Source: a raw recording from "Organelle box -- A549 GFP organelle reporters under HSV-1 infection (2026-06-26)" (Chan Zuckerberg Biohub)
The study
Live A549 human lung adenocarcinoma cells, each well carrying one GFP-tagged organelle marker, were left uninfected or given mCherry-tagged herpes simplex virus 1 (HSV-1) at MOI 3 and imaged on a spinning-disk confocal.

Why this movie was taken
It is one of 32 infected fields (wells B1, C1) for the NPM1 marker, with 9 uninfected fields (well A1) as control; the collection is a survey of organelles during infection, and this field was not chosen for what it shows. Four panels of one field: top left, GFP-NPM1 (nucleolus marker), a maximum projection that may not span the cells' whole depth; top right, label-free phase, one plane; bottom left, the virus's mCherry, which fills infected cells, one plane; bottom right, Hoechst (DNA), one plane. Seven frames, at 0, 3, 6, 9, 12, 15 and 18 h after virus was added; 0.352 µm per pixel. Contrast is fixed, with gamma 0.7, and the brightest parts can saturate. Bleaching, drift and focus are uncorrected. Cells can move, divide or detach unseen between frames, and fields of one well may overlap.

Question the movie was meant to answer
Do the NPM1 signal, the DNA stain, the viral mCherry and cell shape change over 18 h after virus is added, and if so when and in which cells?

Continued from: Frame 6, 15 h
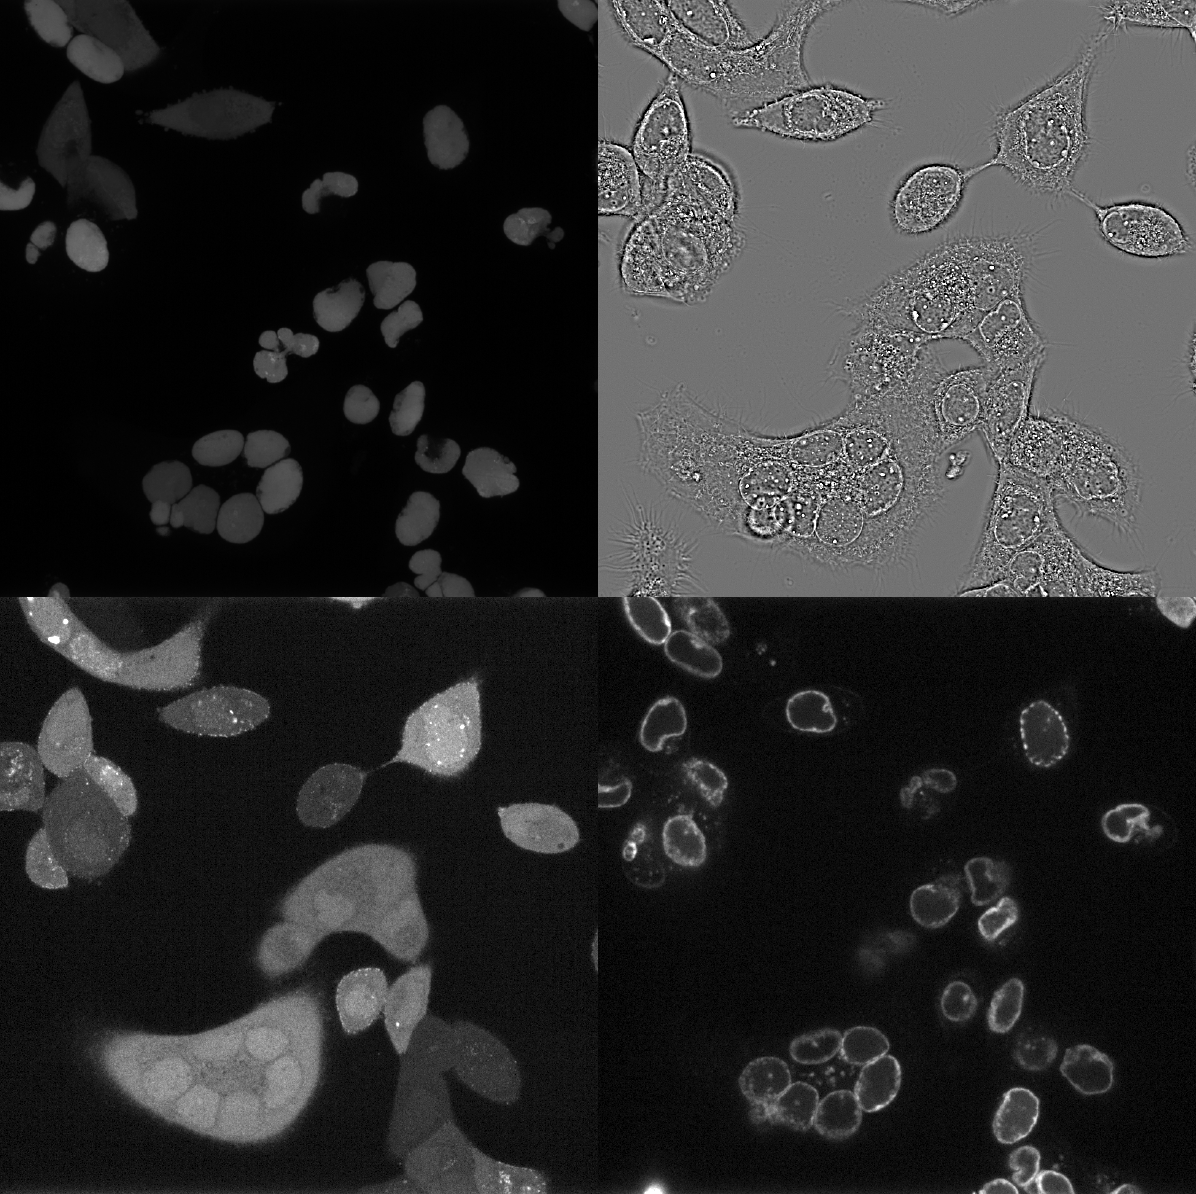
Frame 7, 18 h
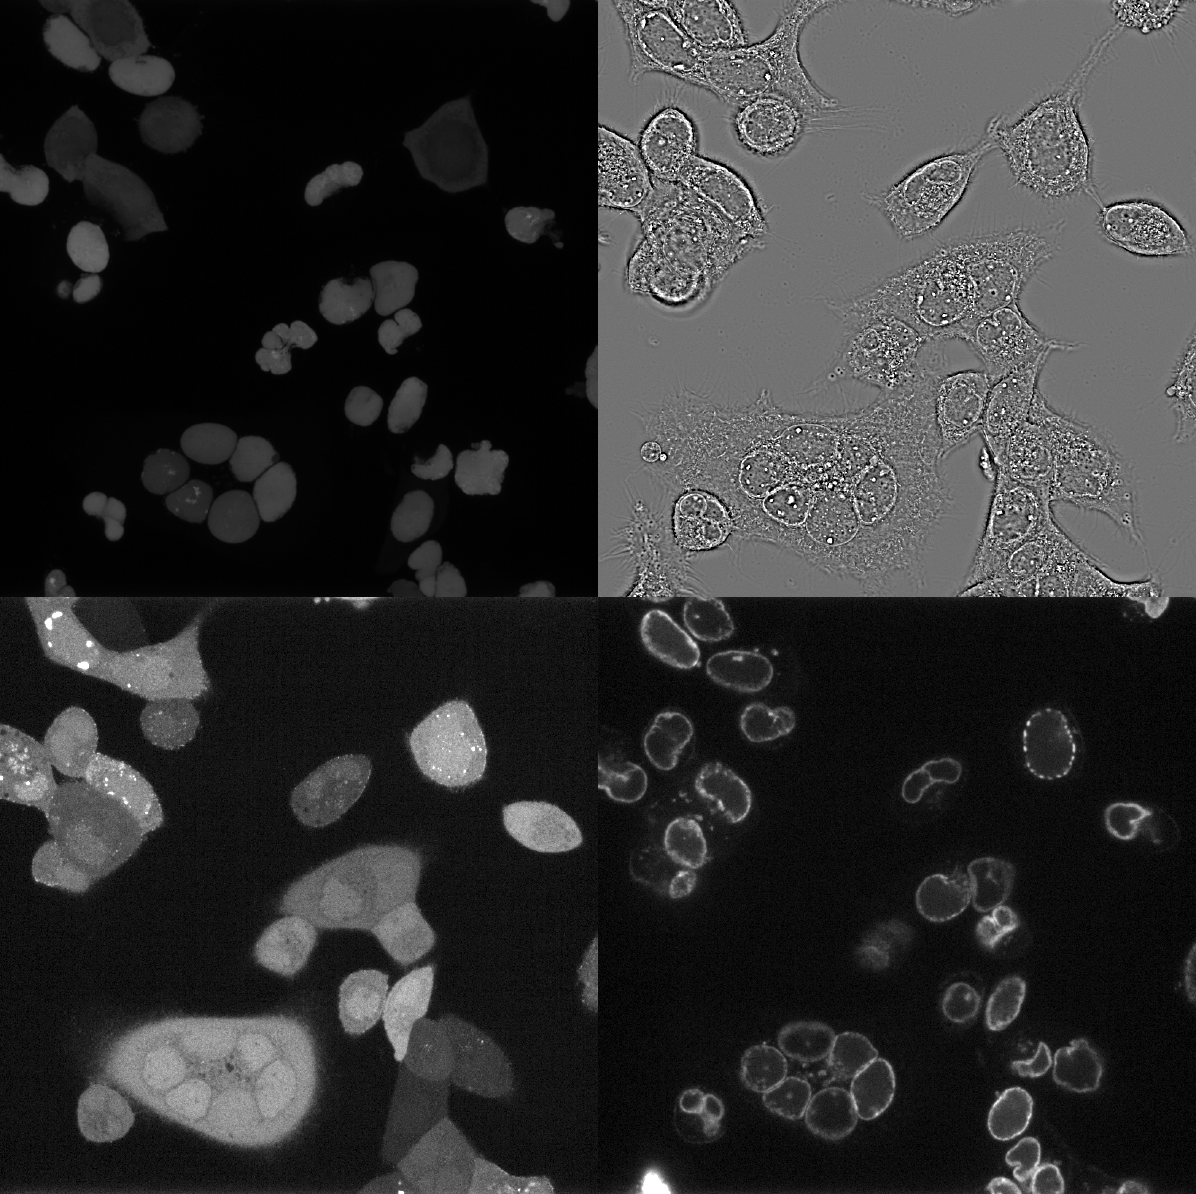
NPM1 retention has now failed in the triangular cell too. NPM1 was almost wholly nuclear there at 15 h; nuclear signal has since fallen about threefold and the cytoplasm has risen to slightly above it, while the cell's summed signal changed by only about a tenth and the Hoechst beads stay in place. Existing protein has therefore redistributed while chromatin has not, which fits a ruptured or very permeable envelope, though failed import with continued export remains possible. Its rim had beaded well before, so beading did not coincide with escape, and it is not required: the spindle cell, now rounded, combines whole-cell NPM1 with a continuous rim. One lower cell shows only a trace of cytoplasmic NPM1 with most still nuclear, perhaps a slow or early leak.

In the upper group, the left and right cells are now clearly brighter in mCherry than the centre, with sharp steps, so they are separate and only the two-nucleus centre is probably fused. The large syncytium persists with six nuclei. Two of them, the dim pair that was uniform at 15 h, have regained small NPM1 foci, so NPM1 can re-aggregate late. A round cell with a lobed nucleus that overlay its edge has probably moved off, so it had not fused.

Most cells still in view remain attached and retain mCherry, so nuclear remodelling precedes any widespread lysis here.

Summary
HSV-1 uses the nucleus to express and copy its genome, and these cells' nuclei are progressively remodelled. At 0 h nucleoli varied, many with compact NPM1 masses. By 3 h these had loosened into granules, and by 6 h most cells had retracted, before most showed mCherry. mCherry was first detectable at 6 h in about seven cells, spread by 9 h and reached nearly the whole field by 12 h. In positive cells NPM1 became nearly uniform and Hoechst formed a rim around a dark interior, probably as replication compartments displaced chromatin, although viral DNA was not labelled. Between 6 and 9 h a central group of outlined cells came to share even mCherry, and by 12–18 h six nuclei, two of them from one binucleate cell, ringed a common cytoplasm, probably a syncytium. A nearby two-cell pair probably fused in the same interval. NPM1 then filled whole cells: the earliest bright mCherry cell by 12 h, the spindle, tapered and an upper-edge cell by 15 h and the triangular cell by 18 h. Chromatin stayed in place, suggesting leaking envelopes or failed import. Most cells still in view remained attached at 18 h.

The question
All four features change, and uninfected fields show that most of this is not routine culture or imaging. mCherry rises from 6 h, first in a minority. Hoechst rims and uniform NPM1 appear in clearly positive cells at 6 h and are widespread by 12–18 h; two uninfected fields keep compact nucleoli, filled nuclei and no mCherry throughout. Mean nuclear NPM1 falls by over half here but by no more than about a fifth in those controls, so bleaching explains little. Cell-covered area drops from about 91% to 54% by 12 h and recovers only slightly, while uninfected cells keep dividing and fill their gaps; two other infected fields also retract. Early loosening and retraction include mCherry-negative cells, so the reporter lags or misses the response. Whether the control well received a mock inoculum is unknown, and three-hour gaps prevent exact timing.

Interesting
1. NPM1 escapes the nucleus in only some cells, and mCherry level does not predict which: a cell with over tenfold less mCherry lost retention before the triangular cell. Escape is clear; rupture is moderately likely, with dilated pores (PMC6584977) or failed import as alternatives. Imaging a lamin marker and an NLS-tagged reporter every few minutes would separate them.

2. Six nuclei gather around granular cytoplasm in the probable syncytium, where Hoechst specks lie from 9 h. Similar specks surround nuclei at 0 h and in uninfected cells, so they need not be viral. Microtubules and motors may gather nuclei after fusion. The ring is clear, its mechanism a guess. Mixing differently labelled cells would prove fusion and nocodazole would test microtubules.

3. Nucleolar loosening and retraction begin before mCherry is detectable, in infected but not uninfected wells. Virus entry or early viral proteins are likely, an inoculum effect possible. UV-inactivated virus, a mock inoculum and staining for the immediate-early protein ICP4 would separate these.

